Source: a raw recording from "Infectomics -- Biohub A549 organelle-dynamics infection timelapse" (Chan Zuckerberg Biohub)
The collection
Live A549 human lung adenocarcinoma cells carrying a fluorescent organelle reporter are imaged in 3D over time on Mantis, a combined label-free and light-sheet fluorescence microscope, with or without virus. For this marker there are 8 uninfected fields (wells B1, B3) and 8 Zika virus fields at MOI 5 (B2, C2). Fields of one well may overlap, so they are not independent replicates.

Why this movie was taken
It is an uninfected control, with no virus or vehicle added. It was not chosen for what it shows and may be uneventful. Top: fluorescence, green = G3BP1, a cytosolic protein that gathers in stress granules. A magenta viral sensor is listed, but this well shows only background there, so its cells appear to lack it. Bottom: label-free phase of the same field, one plane. There are 100 frames, 10 min apart, from 15 to 31.5 h after the plate's other wells were infected; 0.189 µm per pixel. Fluorescence is a projection that may not span the cells' depth, at fixed contrast with gamma 0.7; the brightest parts can saturate. Bleaching, drift and focus are not corrected.

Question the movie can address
How are G3BP1 distribution and brightness, cell shape and cell behaviour over these hours without virus, as a baseline for the infected wells?

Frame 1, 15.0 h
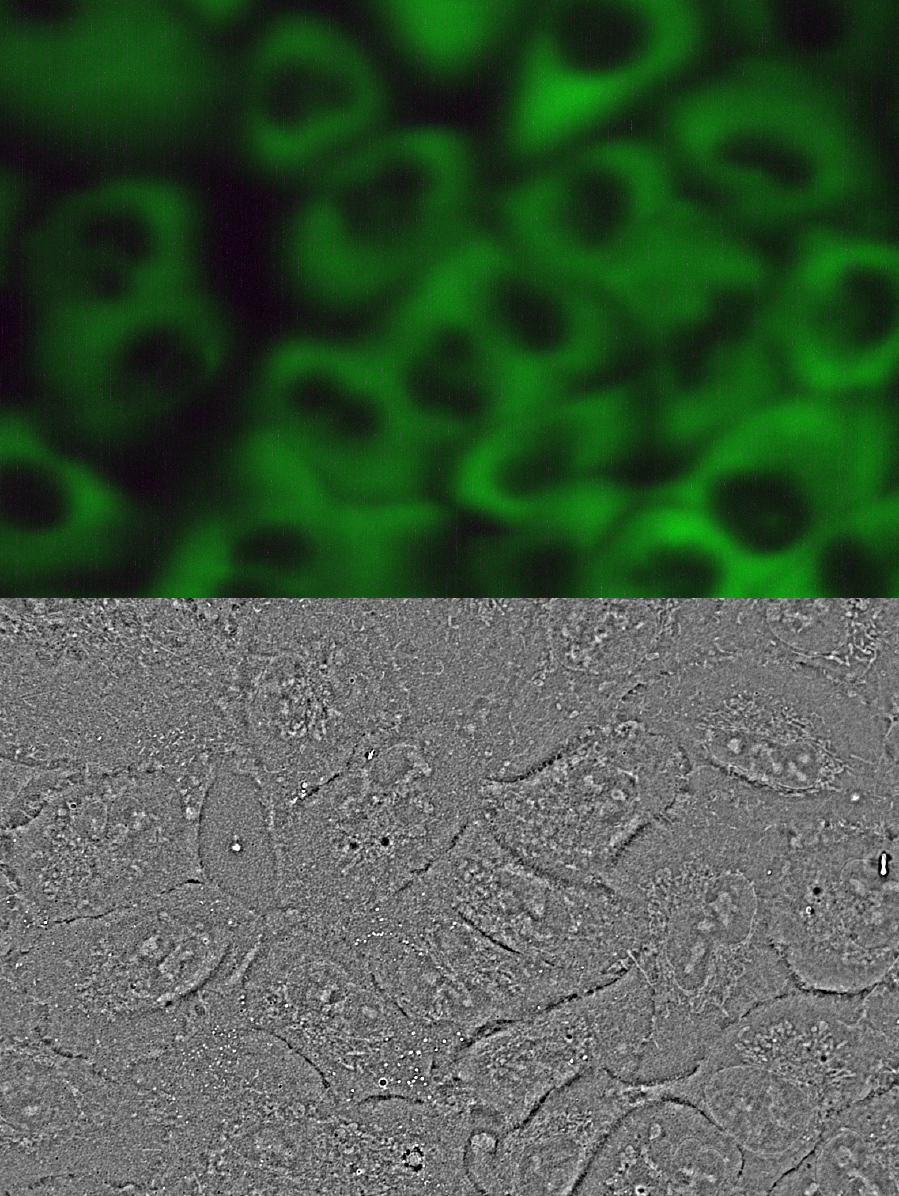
These A549 cells, an epithelial line from a lung adenocarcinoma, form a nearly closed sheet and are in an unstressed-looking state, with G3BP1 spread smoothly through the cytoplasm and largely excluded from the nuclei, which appear as dark ovals. G3BP1 is an RNA-binding protein. In other work, when stress stalls translation initiation, for instance after the kinase PKR senses viral double-stranded RNA, untranslated mRNA leaves polysomes and G3BP1 condenses with it into stress granules. Flaviviruses such as Zika are known to interfere with this assembly, so the infected wells ask whether G3BP1 condenses, stays diffuse or is redistributed. These uninfected cells show what growth, crowding and repeated imaging do by themselves.

No cell shows bright cytoplasmic puncta, although the soft fluorescence could hide small granules. Signal differs between neighbours, probably through reporter expression and cell thickness together. A faint spot within one large nucleus could be nucleolar signal or cytoplasm above or below it. In phase, the cells are flat and spread, with prominent nucleoli and organelle-rich cytoplasm around the nuclei, including a few dense droplets that are probably lipid. Neighbours abut along sharp borders, and a lens-shaped space without G3BP1 signal on the left is probably bare substrate. No cell is clearly rounded for mitosis or blebbing.

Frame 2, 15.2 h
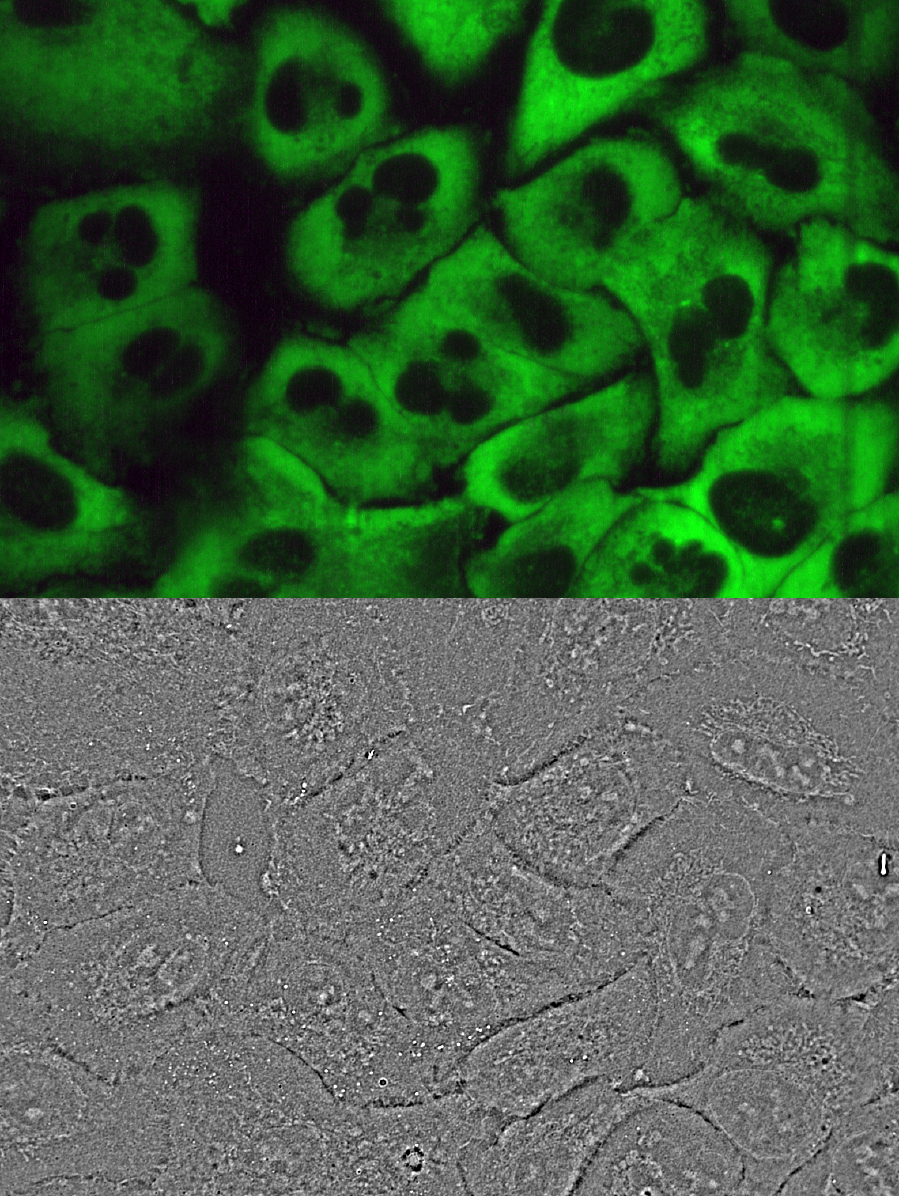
The cells have hardly changed in 10 min: in phase they keep the same borders and neighbours, and G3BP1 stays cytoplasmic with no widespread granules. Its sharper, brighter signal reflects better fluorescence focus, not new protein, so this frame is the better baseline.

The sharper view corrects the impression of simple oval nuclei: many cells exclude G3BP1 from two or three adjoining rounded compartments. These are probably lobed or multiple nuclei, which would fit this aneuploid cancer line, though some of the smaller ones could be vacuoles. The cytoplasm has a fine mottle, probably where organelles exclude the protein.

One cell right of centre has a few tiny bright specks in the cleft between its nuclear lobes, either small G3BP1 assemblies or cytoplasm squeezed there. The large nucleus at lower right still holds its spot, now compact, so it is a persistent local concentration, although the projection cannot place it inside the nucleus.

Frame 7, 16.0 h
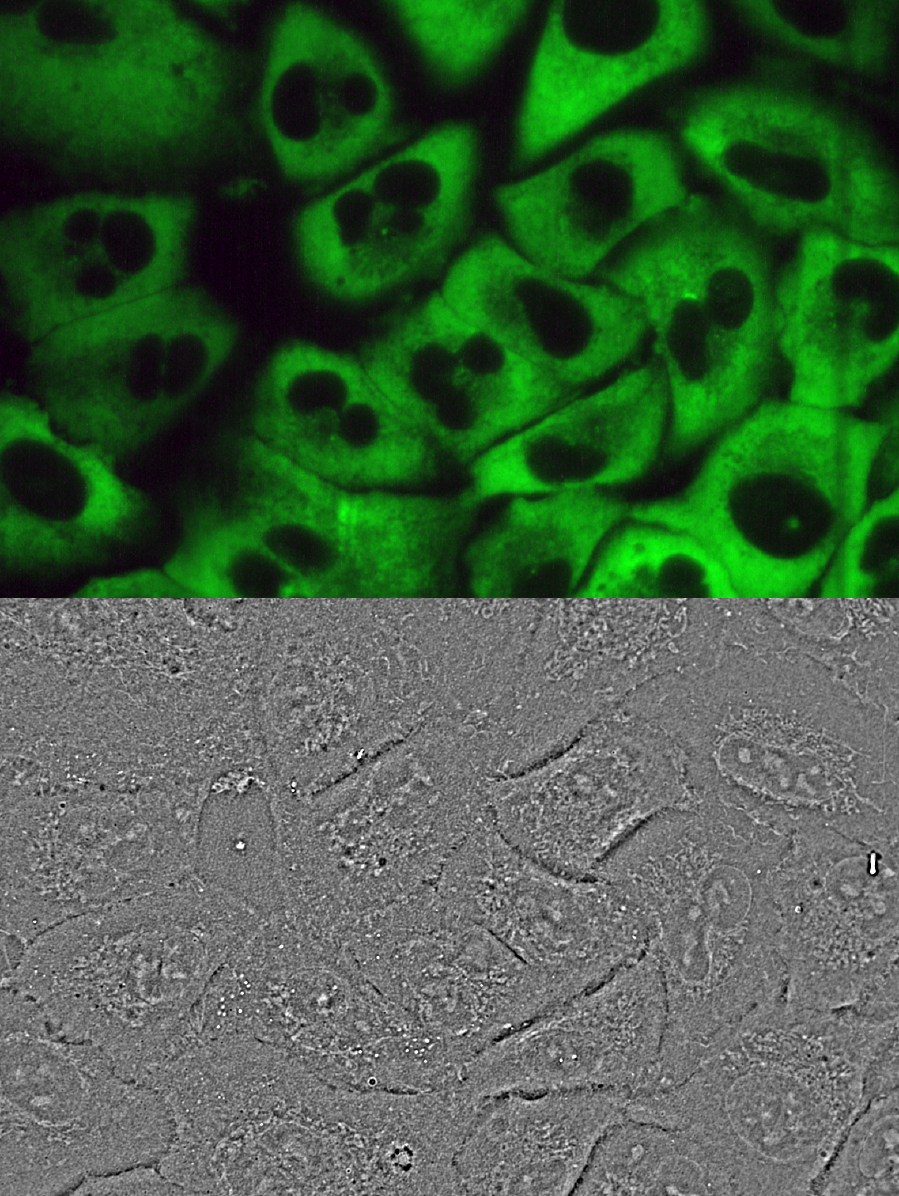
The monolayer stays unstressed over these 50 min while its cells slowly rearrange. G3BP1 remains diffuse in the cytoplasm, without the cell-wide granules expected if translation initiation had stalled. The bright specks beside the nuclear cleft right of centre persist, shifting only slightly and looking more like a short bar by 16.0 h. A lasting local G3BP1 accumulation now seems more likely than chance texture, but a small assembly or a fold of thicker cytoplasm both remain possible. The large nucleus's spot also travels with it.

Phase now outlines that cell's two nuclear lobes, with nucleoli inside and a narrow waist, supporting a lobed nucleus over vacuoles there. Lobes in the central cell have shifted relative to each other, probably by nuclear turning.

Near the end of the interval, the upper edge of the bare space became blunt and granular, with a faint G3BP1 patch there: probably a neighbouring cell's ruffling margin advancing onto free substrate.

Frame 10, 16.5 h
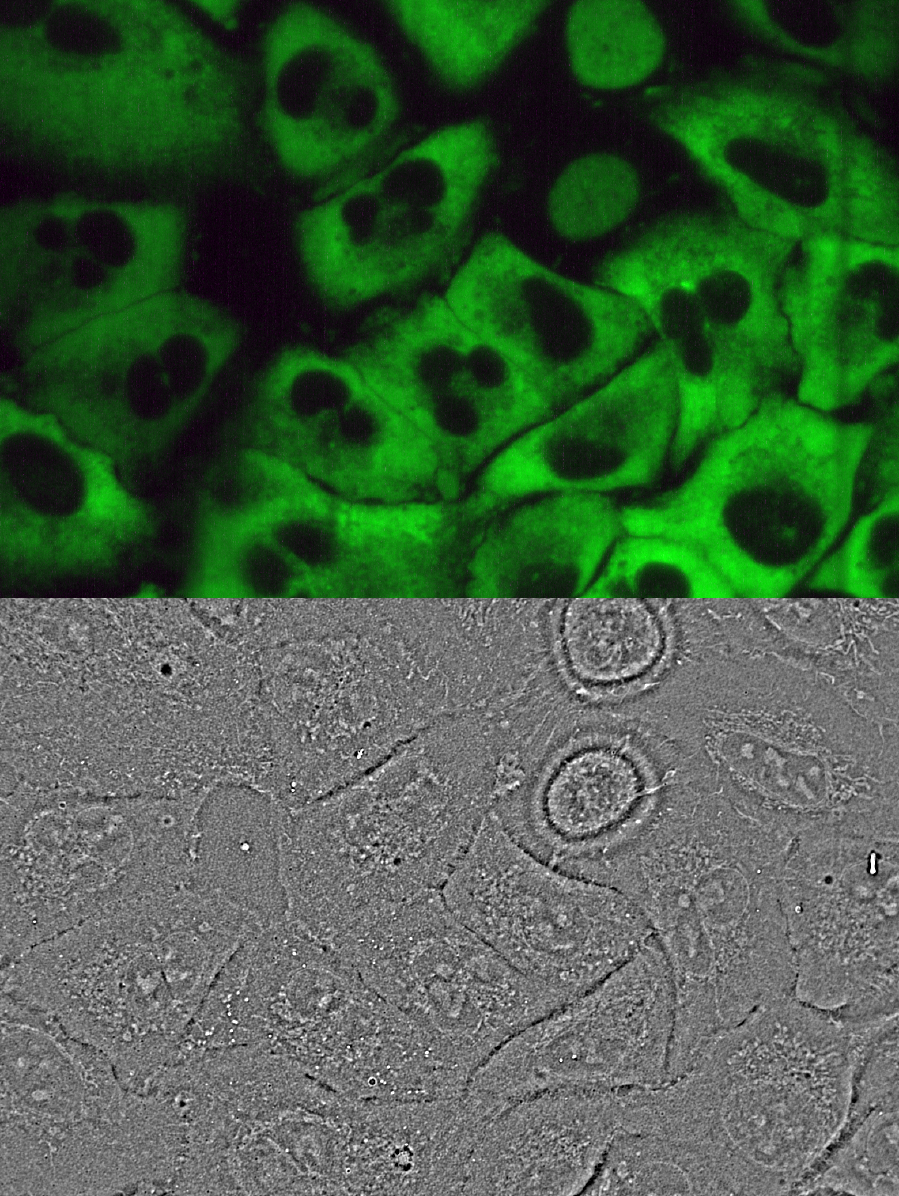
Two neighbouring cells in the upper right round up within about 20 min, most probably entering mitosis. At 16.2 h both are still spread, though the upper one has already lost the sharp dark outline of its nucleus. By 16.3 h the lower cell is nearly round and the upper is retracting, and by 16.5 h both are compact, ringed by fine processes that are probably retraction fibres still holding the substrate. G3BP1 now fills each cell almost evenly, as expected if nuclear envelope breakdown lets it mix into the former nuclear space. That mixing may contribute to their dimming, as may rounding out of the imaged depth. Smooth outlines without blebs argue against apoptosis, but chromosomes are not resolved. Their near-synchrony could mean they are sisters, or be chance.

The remaining cells stay granule-free, and the bright bar beside the nuclear cleft persists. The granular margin at the bare space was gone by 16.2 h, so that ruffle was transient rather than a sustained advance.

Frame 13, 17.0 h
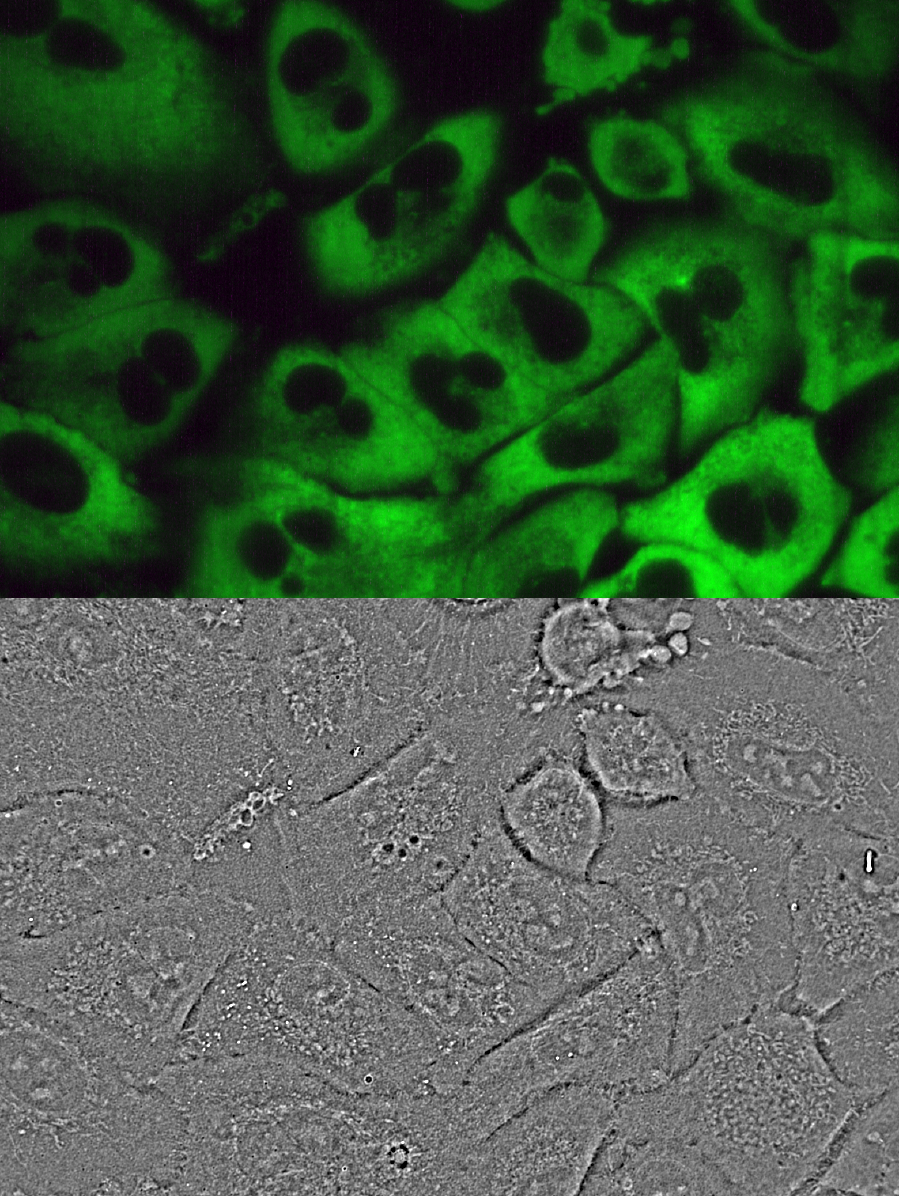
The lower rounded cell divides, confirming that its rounding was mitotic: by 16.7 h two small blebbing cells replace it, and by 17.0 h both are smoothing and respreading side by side. G3BP1 is leaving central areas of the daughters, most sharply in the left one, as expected when nuclear envelopes re-form and exclude it again. The upper cell lags by about 10 min. At 16.8 h it is smaller and heavily blebbed, and at 17.0 h it has a dark nucleus, so it has probably divided too, with its sister beyond the field edge.

Another cell at the top margin has rounded, leaving radiating retraction fibres. The large lower-right cell is retracting, and a line of G3BP1 now indents its smaller nucleus; with exclusion still intact, this could be prophase, and its earlier spot may have been a shallower envelope fold.

A vesicle-rich, G3BP1-containing ruffle now replaces the bare space's outline, so protrusion there recurs. The bright bar beside the nuclear cleft persists, without widespread granules.

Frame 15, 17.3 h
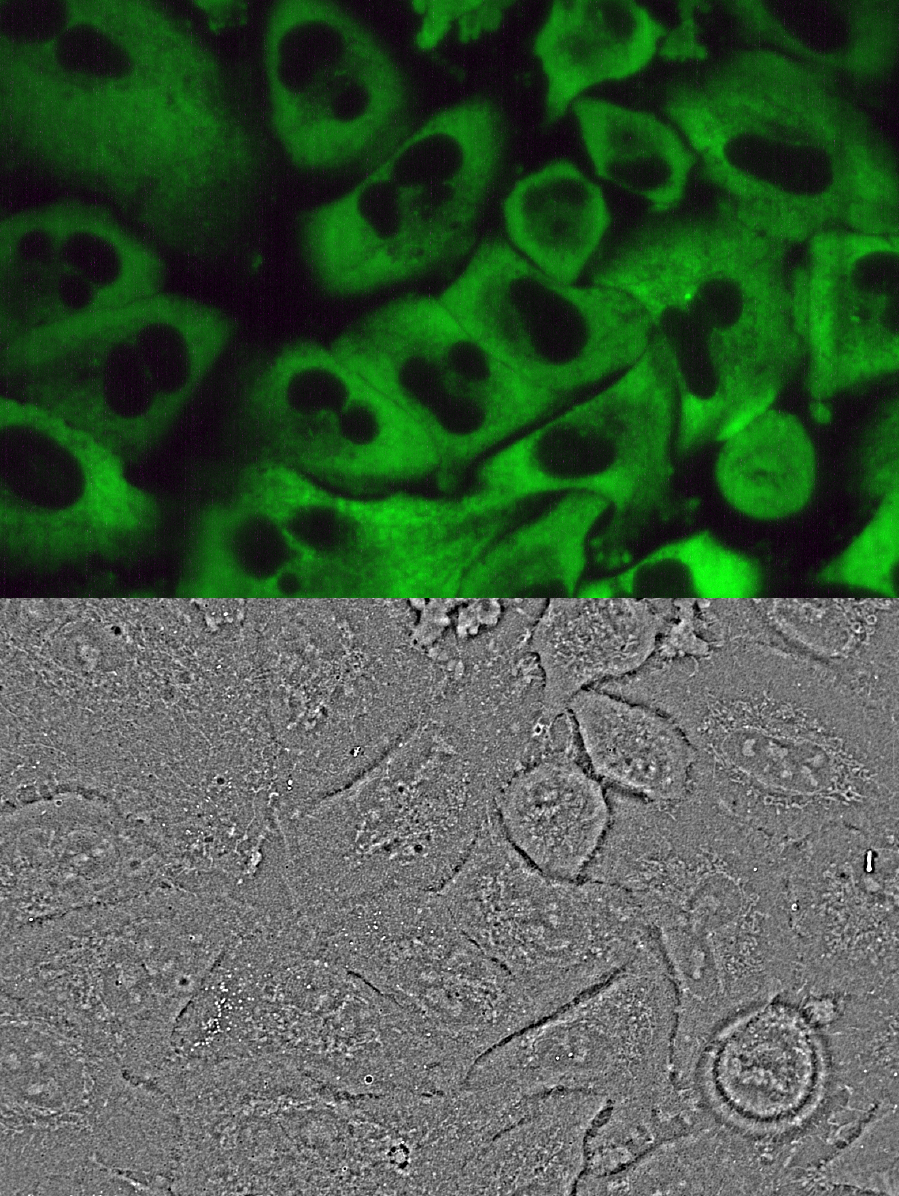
The large lower-right cell enters mitosis, supporting the earlier reading of prophase. By 17.2 h it has pulled in its margins, leaving retraction fibres, and G3BP1 has flooded its former nuclear space. That places envelope breakdown within about 10 min, because exclusion was still clear at 17.0 h. Small dark patches remaining inside are probably condensed chromosomes that exclude the protein. By 17.3 h the cell is a compact sphere with a faint central dark streak, perhaps chromosomes gathering at a metaphase plate. Small vesicular protrusions appear in the space it vacated, probably neighbours' ruffles, and the adjoining cell's G3BP1 brightens along their contact, likely where its edge thickens.

The newer daughters keep rebuilding nuclei: the right one now has a clearer G3BP1-poor nucleus, the left only a broad dim area. The rounded cell at the top margin now shows heavy blebbing, possibly cytokinesis, mostly out of view.

The large upper-left cell spreads into the bare space. Its ruffle flattens, but a thin G3BP1-containing sheet lies behind it and its edge has moved roughly 8–12 µm forward in 20 min, so this protrusion is now a real advance. The bar beside the nuclear cleft has shrunk to a dot, still one cell's local feature rather than a stress response.

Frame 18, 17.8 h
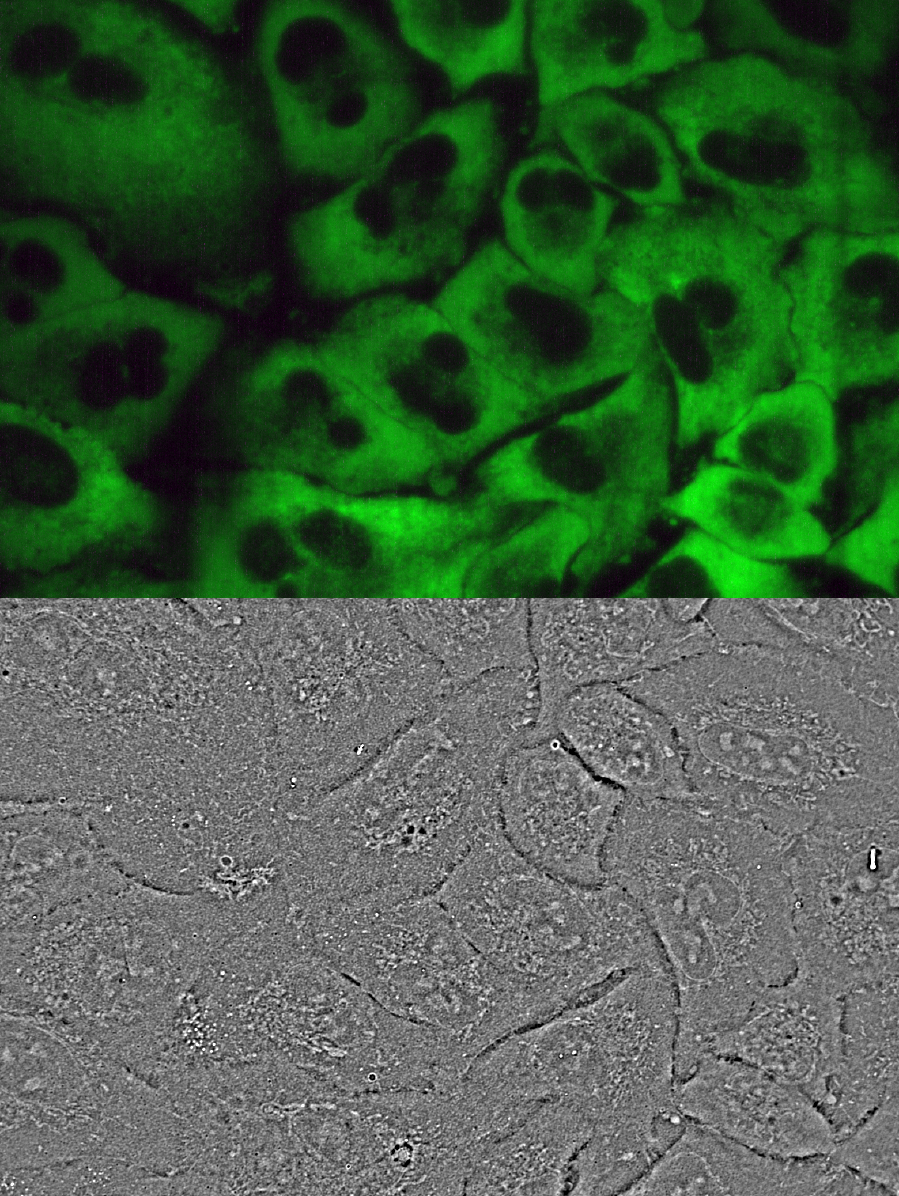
The large lower-right cell divides and its daughters leave mitosis quickly. By 17.5 h two small, blebbing daughters replace the sphere, supporting the metaphase reading and putting envelope breakdown to division at roughly 20 min. The upper daughter holds a curved G3BP1-free band, probably its still-compact chromosomes. By 17.7 h blebbing has stopped, and by 17.8 h both have respread into the vacated space, with dim, partly cleared nuclei. Their brighter G3BP1 more likely reflects cytoplasm returning to the imaged depth than new protein within 20 min.

In the earlier pair, the left daughter's nuclear area, only dim at 17.3 h, gains two dark adjoining lobes that deepen by 17.8 h. Lobed nuclei can therefore appear soon after mitosis here, perhaps because envelopes reform around unevenly gathered chromosomes.

The blebbing cell at the top margin respreads with a dark nucleus, consistent with completed division. The cleft speck persists, and G3BP1 forms no granules even in cells leaving mitosis.

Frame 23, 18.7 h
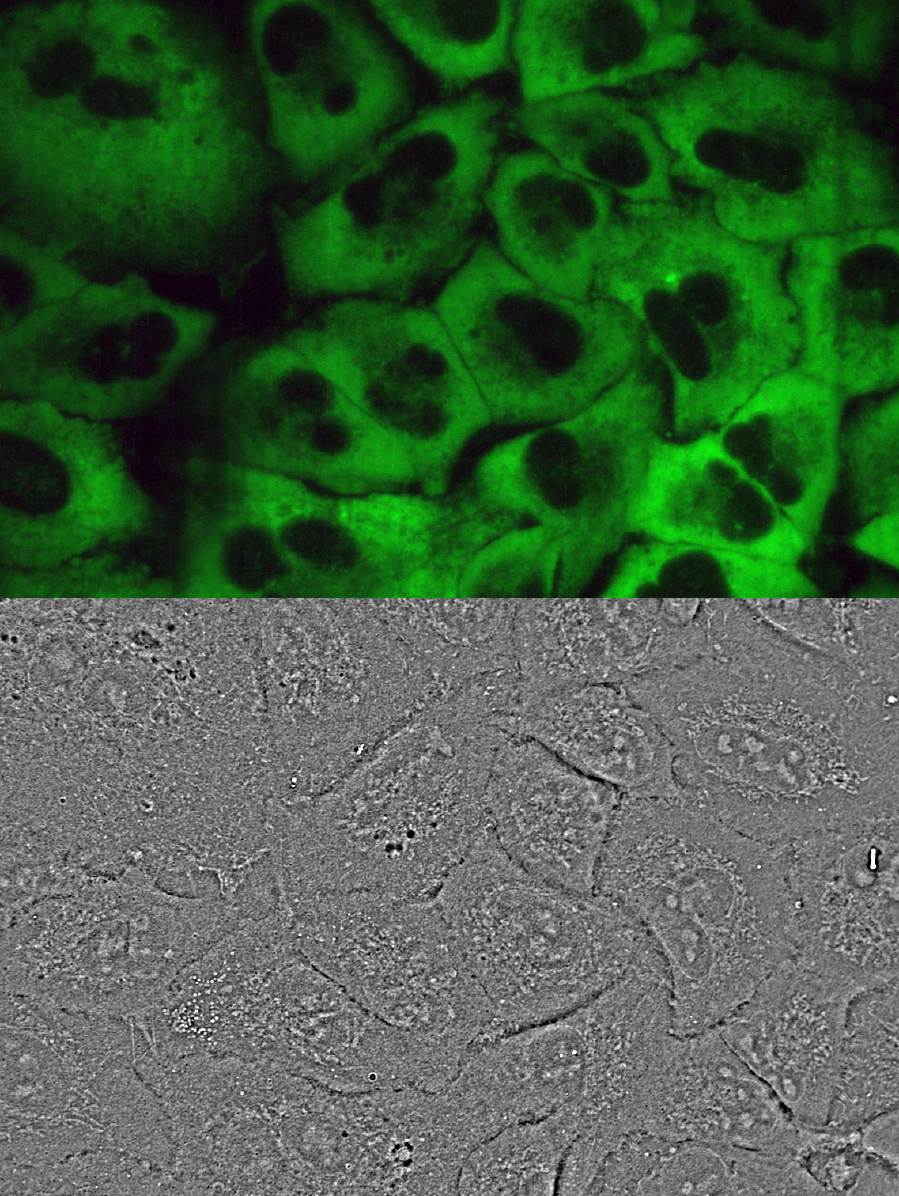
The two daughters of the large lower-right cell finish rebuilding their nuclei and flatten into the sheet. Their dim centres become sharply G3BP1-poor over about 30 min, mostly by 18.3 h, probably as sealed envelopes resume import and nuclei expand while this cytosolic protein stays out. Both nuclei emerge lobed and come to lie close to the shared border, leaving a thin strip of G3BP1-rich cytoplasm there. The lobing reinforces the idea that irregular nuclei can form at mitotic exit. Rounded bodies now visible in phase within the lower daughter are probably re-forming nucleoli. Its spreading and its neighbours' also narrow the clefts around this pair.

In the earlier left daughter, the two distinct lobes have blended into a broader, uneven nuclear area, so nuclear shape is still settling or turning.

The large upper-left cell keeps migrating toward the bare space. Its nuclei move about 6 µm that way in an hour, although its leading edge stalls: the ruffle flattens and only a thin protrusion reappears by 18.7 h. The cell also gains dark droplets in phase and small G3BP1-free spots near its nuclei, possibly vacuoles or lipid. The cleft speck persists; no granules form elsewhere.

